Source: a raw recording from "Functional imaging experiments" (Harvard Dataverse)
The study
27 tethered flies, each expressing GCaMP6s and tdTomato in one mushroom body output neuron type (MBON03, MBON04 or MBON22), were imaged by two-photon microscopy in five 5-min trials: alone, before, during, and 1 h and 2 h after a second fly entered.

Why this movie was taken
It is trial 3 of 5 ("during", second fly just let into the arena) for one head-fixed adult female on an air-supported ball, inferred from its file label to be group-housed. The alone trial is its control. Three stacked panels show one field with MBON22 (MBON-calyx) neurites: top, GCaMP6s (green, calcium); middle, GCaMP6s dF/F (black 0 or less, through purple and orange, to pale yellow 1 or more; F0 is each pixel's 20th percentile); bottom, tdTomato (magenta, calcium-insensitive). Single plane, 0.386 µm/pixel, orientation unknown; 300 frames 1.00 s apart, each averaging 8 raw frames. No timed stimulus; walking and encounters are not shown. Images are rigidly aligned and smoothed, with exposed edges filled by reflection. Focal drift, deformation and bleaching are uncorrected, so changes shared with tdTomato may not be calcium. The authors excluded the first minute because laser-scanning onset appeared to affect fluorescence.

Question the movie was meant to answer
Does calcium in MBON22 neurites change during the trial in which a second fly is let in, and if so where and when, and is any change independent of tdTomato?

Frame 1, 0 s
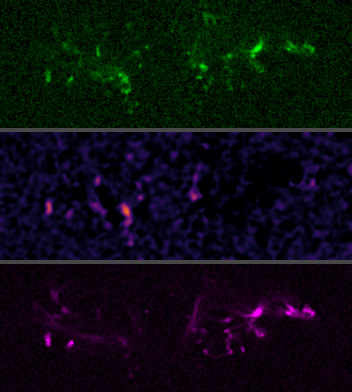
MBON22 is a mushroom body output neuron with dendrites in the calyx, where projection neurons bring odour information to Kenyon cells, and also in the pedunculus and lateral horn; its axon terminals reach the crepine on both sides (PMC4273437). The field alone does not say which of these neurites are in view. In other work, Kenyon cells carry sparse odour codes, and output neurons pool Kenyon cell activity and pass it to circuits that bias behaviour. Synaptic input and spiking admit calcium, which GCaMP6s reports over about a second, so single spikes are not resolved here. The experiment asks whether a newly admitted fly, a source of smell, sight and touch, changes this output. tdTomato fills the same neurites regardless of calcium.

At the start, calcium is probably low throughout the arbor. The neurites form two groups separated by a sparsely labelled gap: one has a long, faint process and compact pieces, the other fine beaded branches and thick segments. Relative to tdTomato, GCaMP6s lies about a third below its typical level for this movie in both groups, and the thickest neurite is at or below baseline. The few sites above baseline, including a compact piece, are ones whose tdTomato is also unusually strong, so focus explains them better than raised calcium. GCaMP6s is relatively strong along the gap-facing edges, where tdTomato is weak, suggesting uneven resting calcium or expression. This is the laser-onset minute, so no social response can be inferred.

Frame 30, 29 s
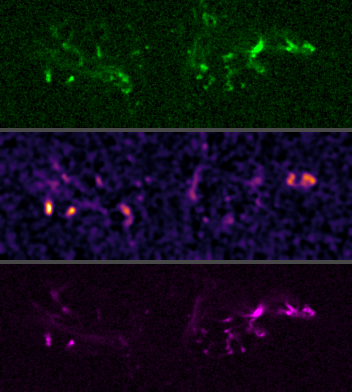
MBON22 probably carries more calcium throughout the arbor than at the start, although the level fluctuates instead of climbing steadily. Relative to tdTomato, GCaMP6s rises by about 40% in the first 14 s, falls back by about 15% by 22 to 26 s, then jumps by nearly a fifth within one second at 27 s and is about half as high again as at 0 s by 29 s. The compact pieces, the outermost thick segments, the fine branches and beads and the thickest neurite all take part, while summed tdTomato stays nearly constant, so focus explains the gain poorly.

The straight gap-facing process and the long faint process add a second effect: their GCaMP6s peak near 10 s came as tdTomato sharpened, and both weakened afterwards, so they also moved through the focal plane.

A gain shared by both groups could mean common input or ongoing spiking, and the abrupt step at 27 s is hard to ascribe to a slow settling of the signal. Laser onset could still raise GCaMP6s selectively, and with encounters unseen, nothing ties this to the second fly.

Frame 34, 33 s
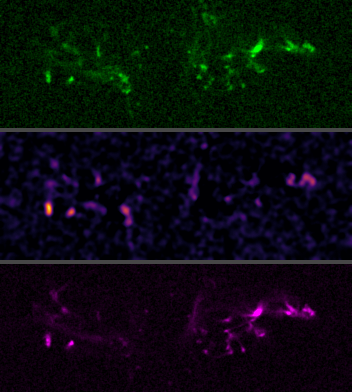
MBON22 calcium probably stays raised for about three seconds and then starts to drop throughout the arbor. Relative to tdTomato, GCaMP6s holds nearly level from 29 to 32 s in the compact pieces, the curved gap-facing edge of their group, the outermost thick segments and the thickest neurite. At 33 s both groups lose about a tenth in a single second, though many sites remain above baseline. tdTomato in the compact pieces and thick segments falls much less than GCaMP6s, so focus explains the loss poorly, and diffuse light outside the neurites barely changes over this second.

Such a shared fall fits a pause in spiking or in common input, with calcium being pumped out. One second is quick for GCaMP6s, but a partial fall is compatible with its decay.

The straight gap-facing process also softens in tdTomato, so movement adds to the change there. This is still the laser-onset minute, and nothing links the drop to the second fly.

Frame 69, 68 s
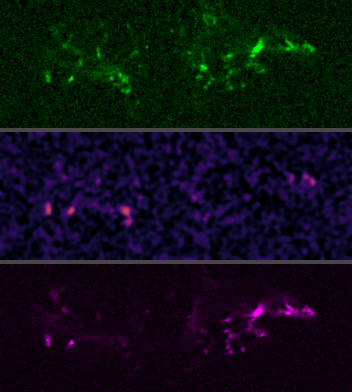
MBON22 probably loses calcium across the whole arbor for about ten seconds and then recovers. The fall that began at 33 s continues, and from 35 to about 42 s GCaMP6s relative to tdTomato is roughly a fifth below its level at 32 s in both neurite groups, including the thickest neurite. It climbs back from 43 s and is restored by 46 to 47 s. Summed tdTomato hardly changes, so movement or bleaching does not account for this; a lull in Kenyon cell drive or in spiking, spreading through the connected neurites, would.

From 46 to 62 s the level wavers, and the strong dF/F at 50 to 56 s in the compact pieces, outermost thick segments and straight gap-facing process is partly focus, because their tdTomato is strong then too. A shorter shared dip of about a tenth follows at 65 to 66 s, partly recovering by 68 s. By then the compact pieces have fallen below their 33 s level in both markers, which points to drift out of the plane.

The long lull lies in the laser-onset minute and the short dip just after it; neither can be tied to the second fly.

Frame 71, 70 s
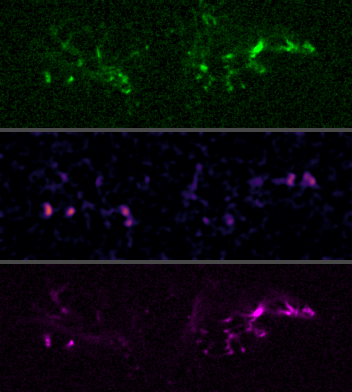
MBON22 probably holds its calcium near its recent level, with no clear burst or pause in the arbor. GCaMP6s dF/F in the compact pieces rises a little at 69 s and eases by 70 s, with tdTomato there moving slightly the same way, while in the outermost thick segments it is held. These steps are no larger than earlier second-to-second flicker.

The largest change lies outside the neurites, where dF/F falls across the whole field. The tdTomato channel darkens by about as much, so this is a loss of diffuse light reaching both detectors and not MBON22 calcium; it had been inflating dF/F most where baseline is dim. The curved gap-facing edge weakens with it, so that edge gives no evidence of a local calcium difference. The straight gap-facing process stands out from 69 s, but drift remains plausible given its earlier tdTomato changes.

The excluded minute has passed, yet these two seconds show no response attributable to the second fly.

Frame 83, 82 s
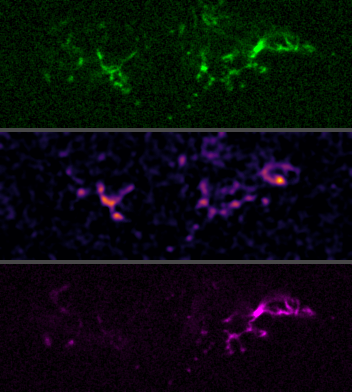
MBON22's neurites probably shift through the imaging plane here, so the largest GCaMP6s changes are better explained by brain movement than by calcium. Until 76 s the arbor stays much as before, with the compact pieces and outermost thick segments modestly raised. The compact pieces and straight gap-facing process then weaken at 78 s, return at 80 s as tdTomato sharpens in them and in the long faint process, and fade again by 82 s in both channels.

By 82 s other stretches of the arbor have come into view: a forked branch in the compact-piece group and a looped stretch of the thick segments. The loop's dF/F matches a new tdTomato outline. The fork has little tdTomato, so added calcium there cannot be ruled out, but its new shape and the low baseline of pixels it rarely occupies favour movement.

Such back-and-forth shifts within two seconds suggest that the fly moved its body, perhaps by walking or straining, rather than slow drift alone. Even if the second fly prompted this, it would not show an MBON22 response.

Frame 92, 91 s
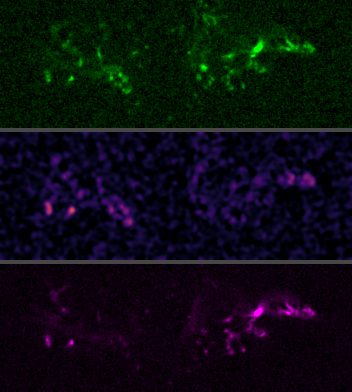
MBON22's arbor probably rocks between two positions relative to the imaging plane, and calcium probably dips briefly in all of it near 90 s. The forked branch and looped thick segments fade together from 82 to 86 s, partly reappear at 88 s and are largely gone by 91 s. The compact pieces do the opposite, brightening in GCaMP6s at 86 s, dimming at 88 s and returning strongly by 91 s, when their tdTomato is also sharper and the tdTomato loop has given way to separate thick segments. This alternation fits movement better than spiking, and the fork's return with the loop weakens the calcium explanation left open at 82 s.

The dip is different. At about 89 to 90 s GCaMP6s falls relative to tdTomato in the compact pieces, outermost tip, loop, fine branches and thickest neurite alike, by about 10% overall, and recovers by 91 s while summed tdTomato stays steady. A short pause in common input or spiking would do this.

Diffuse light also increases from 88 s in both channels, inflating dF/F outside the neurites and partly hiding the dip. The fly's movements may cause the shifts, but nothing ties either change to the second fly.

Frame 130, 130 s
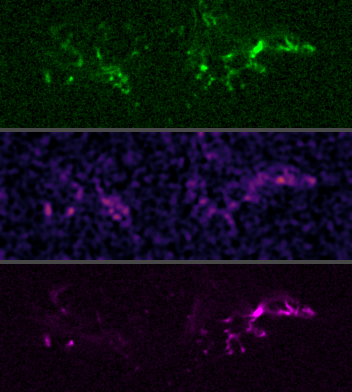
MBON22's arbor probably drifts and rocks around the earlier position until about 117 s, with small calcium rises shared by both groups. A brief excursion near 93 to 94 s brings the looped thick segments into view before the compact pieces and outermost tip return. From 98 to 117 s these two are repeatedly strong, but their dF/F peak near 111 s comes with equally sharp tdTomato in them and in the straight gap-facing process, so that peak is focus.

The better calcium candidate is near 107 to 108 s, when GCaMP6s rises about 10% relative to tdTomato in the compact pieces, tip, beads and thickest neurite together. The ratio is again a few per cent high in both groups for much of 121 to 130 s. Shared Kenyon cell input or spiking could do this.

By 130 s the compact pieces and tip have weakened as tdTomato fades in them and in the straight and long processes, which fits tissue moving out of the plane. The apparent gain along the thickest neurite and fine branches owes much to diffuse light, which rises in both channels. With the second fly unseen, no social cause can be assigned.

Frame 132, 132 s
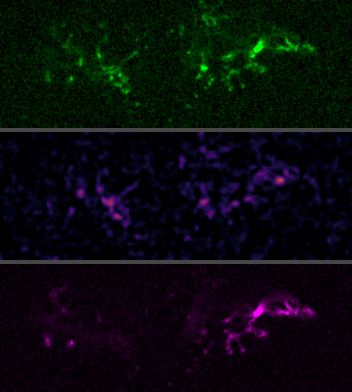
MBON22 calcium probably eases slightly by 132 s, from the modestly raised level at 130 s. GCaMP6s relative to tdTomato falls by about 6%, while the thickest neurite and its fine branches keep nearly the same GCaMP6s. Their break-up into scattered dF/F patches follows a loss of diffuse light that darkens the tdTomato channel as well, so most of the fading there is not neuronal.

The compact pieces lose dF/F at 131 s as their tdTomato dims in step, which fits a small shift out of the plane.

One spot within the thick segments stays raised while the outermost tip fades. tdTomato at that spot strengthens with GCaMP6s, so the spot reports displaced tissue and not persistent local calcium. The curved gap-facing edge also remains raised, and a thin process running from it toward the gap becomes clearer in GCaMP6s. tdTomato is too faint there to separate calcium from focus, and no social response is evident.

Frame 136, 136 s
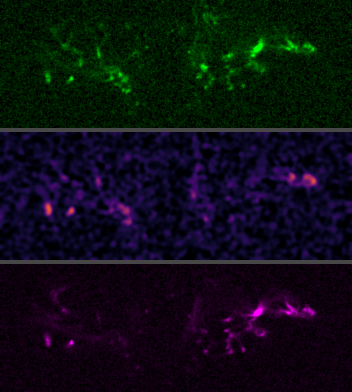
MBON22 calcium probably dips across the arbor at 133 to 134 s and recovers by 135 to 136 s. GCaMP6s relative to tdTomato drops by about a tenth in both groups and then returns, while summed tdTomato stays steady. A pause of a second or two in common input or spiking would produce this.

The arbor also shifts back toward an earlier position: tdTomato in the thick segments changes from an arching outline toward separate pieces, the pairing seen at 91 s, and the compact pieces and outermost tip return in both markers. From 134 to 136 s GCaMP6s in the compact pieces brightens by about a quarter while their tdTomato hardly changes, so recovering calcium probably contributes there. The thickest neurite recovers less in proportion, but its dF/F is dulled because it is near the top of the display range.

Diffuse light jumps at 136 s in both channels and inflates the last step. The spot that stood out at 132 s is gone by 134 s in tdTomato as well, as expected of displaced tissue. No response to the second fly can be inferred.

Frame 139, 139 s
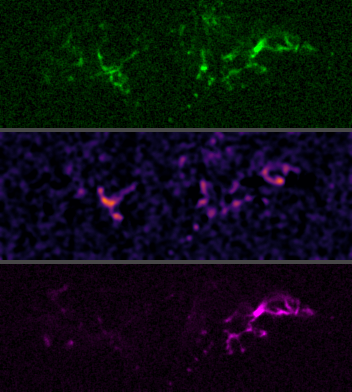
MBON22's arbor probably swings back to the alternative position seen at 82 s, slowly at first and then mostly within the last second, and its calcium probably falls a little as it does so. The outermost thick segments lose GCaMP6s dF/F from 137 s and end below baseline, while the looped stretch beside them strengthens and its tdTomato outline becomes continuous by 139 s. A row of small beads near the gap also sharpens in both channels.

The forked branch reappears with the loop, as at 82 and 88 s. Its tdTomato remains too faint to exclude calcium, but this repeated pairing, with neighbouring parts falling below baseline, favours tissue displacement over spiking or shared Kenyon cell input.

The compact pieces hold their signal at 137 s, drop by 138 s and nearly vanish by 139 s, with GCaMP6s and tdTomato falling by nearly the same fraction, so their loss is displacement. In the beaded group, by contrast, GCaMP6s at 139 s is about a tenth or more lower than tdTomato predicts in the loop, branches, tip and thickest neurite, so the loop's gain occurs against lower calcium.

Leg or proboscis movements could displace the brain this way, but the fly's behaviour is unseen, and no social response is evident.

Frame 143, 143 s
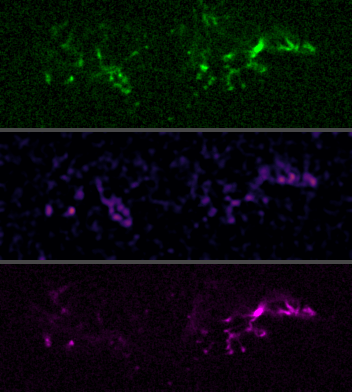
MBON22's arbor probably holds the alternative position for another second, then rocks back toward the earlier one in jerks, while calcium recovers from its small dip. The looped stretch and forked branch keep their GCaMP6s dF/F at 140 s, weaken together at 141 s, partly return at 142 s, and by 143 s have given way to separate thick segments and fine beads. tdTomato follows the same reversals: its loop opens at 141 s, partly re-forms, then breaks up. The compact pieces reappear in both channels at 141 s and are clearest in GCaMP6s at 143 s. This reciprocal exchange within a second fits body movement better than calcium entering and being cleared.

Beneath the exchange, GCaMP6s relative to tdTomato rises by about 10 to 15% from 140 to 142 s in both groups, including the thickest neurite, so input or spiking probably resumes. At 143 s the beads and outer thick segments stay modestly above baseline although diffuse light drops sharply in both channels, so that signal comes from the neurites; new focus may also contribute. Nothing links the recovery to the second fly.

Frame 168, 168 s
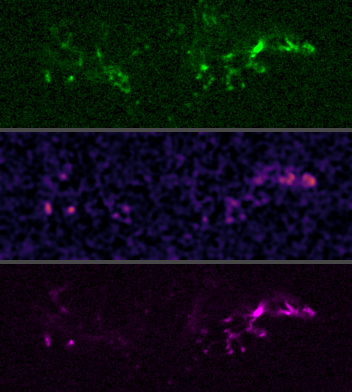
MBON22 calcium probably dips by about a tenth across the arbor at 146 to 149 s, while the arbor makes another excursion to the alternative position and back. GCaMP6s is low relative to tdTomato in the compact pieces, tip, loop, branches and thickest neurite over these seconds and recovers by 150 to 151 s, with summed tdTomato steady. A lull in shared input or spiking would fit.

The strong dF/F that follows need not mean a calcium burst. By 151 s, and again at 155 s, the forked branch, looped thick segments and beads near the gap are strongly raised as tdTomato forms the loop and dims in the compact pieces. By 160 s the compact pieces and outermost tip have replaced them, and after an intermediate view at 164 s they are strong again at 168 s.

At 168 s their dF/F exceeds that at 143 s although tdTomato is much the same, but diffuse light, in both channels, is also much higher and accounts for most of the difference. No lasting calcium gain or social response is evident.

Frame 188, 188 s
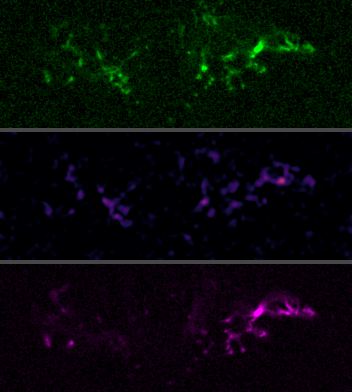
MBON22's arbor probably keeps shifting through the imaging plane, increasingly in intermediate positions. At 171 s GCaMP6s weakens in the compact pieces while the looped thick segments strengthen, and by 175 s the compact pieces and outermost tip dominate again. At 178 s the loop, forked branch and a row of fine branches and beads leading toward the gap are raised, while the compact pieces fall to near baseline. From 181 to 185 s compact pieces and loop are both modestly raised, so the earlier two-position picture was too simple.

The largest excursion of this stretch comes at 187 s: the loop, fork and bead below the loop peak in GCaMP6s as tdTomato forms its fullest loop, and the compact pieces and tip dim. GCaMP6s in the beaded group is also somewhat higher than tdTomato predicts, so a small, brief calcium rise may ride on the shift.

By 188 s the excursion is over and diffuse light has dropped steeply in both channels, yet the fork, loop and a bead near the gap remain above baseline, so their signal comes from the neurites. No sustained arbor-wide rise or social response is evident.

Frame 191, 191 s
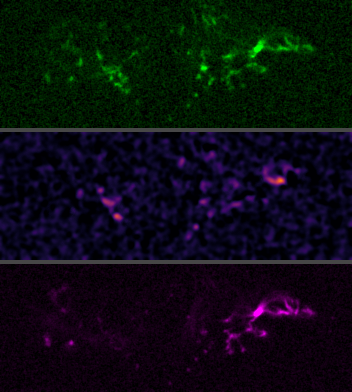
MBON22 calcium probably dips slightly across the arbor from 189 to 191 s while the tissue settles further into the alternative position. GCaMP6s falls 5 to 10% relative to tdTomato in both groups, including the loop, fine branches, tip, compact pieces and thickest neurite.

The selective dF/F gains are therefore better explained by a small tissue shift than by a calcium burst. The looped thick segments stay raised throughout, and their strongest spot spreads along the loop by 191 s as the tdTomato arch above becomes more continuous; GCaMP6s there rises less than tdTomato. Over the same three seconds the outermost tip and the compact pieces lose their raised dF/F, mostly by 189 s, the same pairing seen in earlier excursions. Two small beads trailing from the gap-side cluster also emerge, with faint tdTomato counterparts.

The forked branch concentrates its signal into two stronger spots while its tdTomato stays too faint to test focus. Diffuse light returns at 189 s and is higher at 191 s in both channels, inflating dF/F there and in the loop. No social response is evident.

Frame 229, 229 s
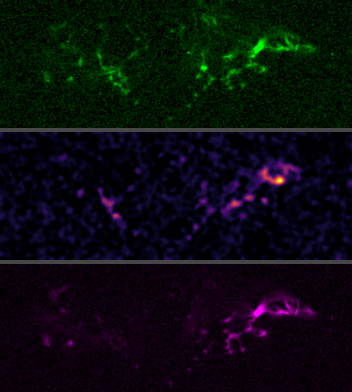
MBON22 probably carries more calcium by 229 s than at 191 s across most of its arbor, although the arbor is still shifting through the imaging plane. At 197 and 210 s GCaMP6s dF/F is spread between the looped thick segments and the outermost tip, an intermediate position. At 204, 206, 223 and 229 s, and most strongly at 220 and 226 s, the loop dominates and the tip fades, and tdTomato forms the fuller loop at the same times.

The useful comparison is 229 s with 191 s: tdTomato has nearly the same outline, yet GCaMP6s relative to tdTomato is 10 to 20% higher in the loop and the branches below it and in the thickest neurite, and higher again in the dimmer compact pieces. Diffuse light is lower, so it does not explain the gain. Part of the contrast arises because 191 s fell within a shared dip. GCaMP6s had already recovered by 194 s, and a brief shared peak of about a tenth comes at 214 s. Common input or spiking would fit.

The forked branch peaks with the loop's excursions but is weaker at 229 s while the loop is strong, so local differences remain possible; its faint tdTomato leaves this unsure. No social response is evident.

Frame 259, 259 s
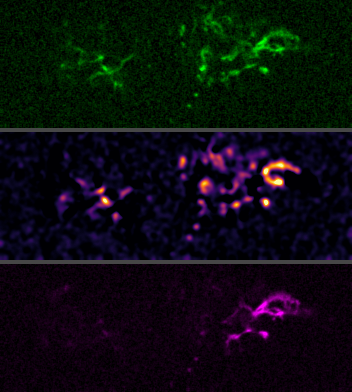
MBON22's arbor probably stays near the alternative position for about 25 s, then makes its largest excursion yet between 254 and 259 s. Through 254 s tdTomato keeps a similar outline, with a short deeper shift at 235 s, and GCaMP6s dF/F in the loop, the branches below it and the fork fluctuates with it. GCaMP6s relative to tdTomato stays close to its 229 s level until about 251 s, so that level is a plateau and not a burst.

By 259 s tdTomato shows a rounder loop, a dimmer thickest neurite and almost no compact pieces, so a different depth is in view. dF/F becomes very strong in the loop, the bead below it, the gap-side cluster and the fork, now a crossing of several branches, while the outer thick segments fall below baseline. In the loop and bead tdTomato rises at least as much as GCaMP6s, so these large dF/F values reflect neurites entering pixels with low baselines and need no calcium rise. The gap-side cluster and fork have too little tdTomato for the same test. No social response can be inferred.

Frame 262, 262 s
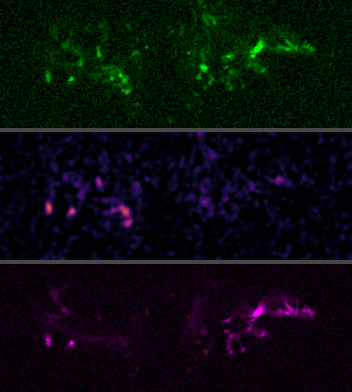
MBON22's arbor stays at the displaced depth for another second, then swings back to the earlier position within about two seconds. Very strong GCaMP6s dF/F persists in the loop, the bead below it, the gap-side cluster and the crossing branches at 260 s, weakens at 261 s and is near baseline across the beaded group by 262 s. tdTomato reverses in step: the loop breaks into separate thick segments, the thickest neurite brightens, and the compact pieces and long faint process return.

This strengthens the displacement reading of the 259 s peak. Had calcium been very high throughout the beaded group, GCaMP6s should probably have left a residue, yet the re-exposed thickest neurite is bright in both channels with almost no dF/F. Local calcium in branches now out of view remains possible.

The compact pieces' moderate dF/F follows their sharper tdTomato. The beads below the fork are also raised, but have too little tdTomato to exclude calcium. No social response is evident.

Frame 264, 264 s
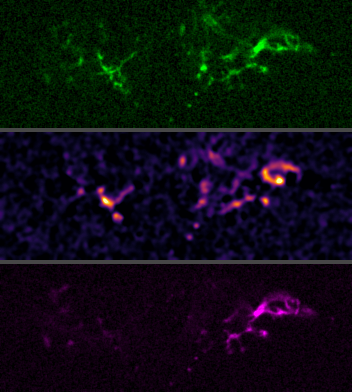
MBON22's arbor probably does not settle after its return at 262 s, but moves back toward the alternative position over the next two seconds, and its calcium probably rises slightly on the way. The loop, forked branch, gap-side cluster and branches below the loop gain GCaMP6s dF/F together at 263 s, and most strengthen by 264 s. tdTomato shifts in parallel: the loop and its arch re-form, the bead below sharpens, and the compact pieces and long faint process fade. Two small beads trailing from the gap-side cluster also reappear in both channels. The thickest neurite stays strong in tdTomato, unlike at 259 s, so this excursion is probably smaller.

Displacement accounts for most of the loop's gain. Between 262 and 264 s, however, GCaMP6s also rises about 10% relative to tdTomato, in both groups and modestly in the thickest neurite, so a small increase in shared input or spiking may be added. Diffuse light rises slightly at 263 s in both channels, too little to explain the loop's gain. A body movement could cause the shift, but no social response is evident.

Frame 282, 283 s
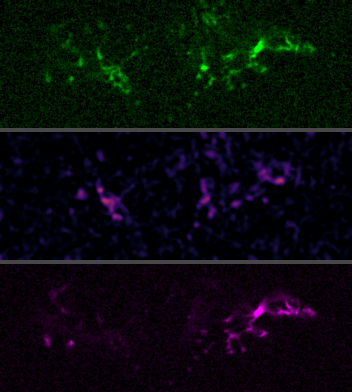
MBON22's arbor probably stays near the alternative position for about 15 s, with a deeper excursion from about 273 to 278 s, then moves back toward the earlier position between 279 and 283 s. GCaMP6s dF/F in the loop, the fork and the branches below the loop fluctuates together and is strongest near 273 to 275 s, when tdTomato also shows a rounder loop and fainter compact pieces, so that peak is mainly displacement, as at 259 s.

Calcium probably changes beneath it. Relative to tdTomato, GCaMP6s remains somewhat high from 264 to 272 s, then falls to about 15% below its 272 s level by 277 s in the loop, fine branches and thickest neurite, and recovers by about 280 s. Summed tdTomato is steady, but the different depth in view makes this less certain than a dip in one position.

By 283 s the loop is only weakly raised as its tdTomato breaks into separate strands, and the fork gives way to a dimmer, beaded patch. The compact pieces are clear again in tdTomato yet stay near baseline in dF/F, partly because diffuse light is low in both channels. The gap-side cluster remains modestly raised, so its signal comes from neurites. No social response is evident.

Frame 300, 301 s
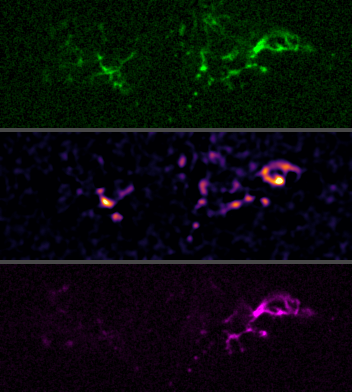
MBON22's arbor probably returns to the alternative position between 283 and 286 s and stays near it to the end of the trial, while its calcium probably sags across the arbor. GCaMP6s dF/F rises together in the loop, the branches below it, the trailing beads and the fork, as tdTomato re-forms the rounded loop and arch and dims in the compact pieces. Displacement therefore explains the jump better than a shared burst of input.

From about 292 to 298 s GCaMP6s lies roughly 10% below its 285 s level relative to tdTomato in both groups, in the loop, branches, fork and thickest neurite, and then largely recovers by 301 s. The summed tdTomato signal is steady, and focus wobbles during these seconds do not account for a shared loss, so a lull in common input or spiking is the simplest reading; green-reporter bleaching is unlikely given the recovery.

The trial thus ends with a small, shared GCaMP6s decrease during high displayed dF/F. Local calcium in the fork, where tdTomato is faint, is neither shown nor excluded, and this movie alone cannot link any change to the second fly.

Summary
MBON22 has dendrites in the calyx, pedunculus and lateral horn and axon terminals in the crepine of both sides (PMC4273437); which of these is in view is not known. Synaptic input and spiking admit calcium, which GCaMP6s reports over about a second, while tdTomato follows neurite position and focus. Two processes are superimposed here. First, GCaMP6s rises and falls relative to tdTomato in both neurite groups together, most simply read as calcium shared across the arbor. The swings are largest in the first minute: low at 0 to 2 s, up by 14 s, down at 22 to 26 s, a jump at 27 s, high to 32 s, about a fifth lower from 35 to 42 s, and restored by 46 s. Later they are about 5 to 15%: dips near 65, 90, 134, 139, 147 to 149, 190, 277 and 292 to 298 s, and small rises near 107, 194, 214 and 264 to 272 s. Second, the arbor drifts slowly through the imaging plane for the whole trial, so the compact pieces fade and the loop grows in both markers, with quick back-and-forth excursions added from about 78 s. The largest came at 259 to 260 s and collapsed by 262 s, with tdTomato reversing in step. These shifts produce the strongest displayed dF/F, so high dF/F at the end does not mean high calcium.

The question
Yes in part: GCaMP6s changes in both neurite groups, and some of that change is independent of tdTomato. After the excluded minute, once GCaMP6s is compared between moments with matching tdTomato images, the two groups still fluctuate together (correlation about 0.57), while the same measure for tdTomato is near zero (0.05). These changes are small, brief and go both ways; no sustained rise appears. The largest dF/F events (82, 139, 259 to 260, 286 to 301 s) are mainly movement. The second fly is not implicated: in this fly's alone trial the groups are coupled just as strongly (about 0.59), and GCaMP6s rises more, by up to about 30%, in its last 30 s. The slow climb at the start of this trial lies in the excluded minute, and without timed encounters no change can be assigned to the second fly.

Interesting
1. Both groups share calcium-like fluctuations lasting from a second or two to about ten seconds. Common input or spiking spreading through the neuron could couple them, and walking is a candidate driver, since in other work walking bouts accompany a brain-wide rise in activity (PMC10168698). That the fluctuations are shared is fairly certain; their cause is a guess. Ball tracking with volumetric two-marker imaging would test it.

2. The arbor drifts and jerks through the plane. Jerks also occur in the alone and before trials, so they do not need a second fly in the arena. Posture, walking or proboscis movements are possible sources.

3. Diffuse light flickers in the GCaMP6s and tdTomato channels together, about five times more than in the alone and before trials and again, less strongly, 1 and 2 h after the second fly entered. It is therefore not neuronal calcium. Stray or reflected light altered by the second fly is one guess; a synchronised arena video would test it.

4. The fork and gap-facing branches have strong GCaMP6s but faint tdTomato (0, 82, 301 s). Resting calcium may be higher there, or the reporters may distribute unequally. Expressing a calcium-insensitive green protein with tdTomato, or lowering calcium, would separate these.

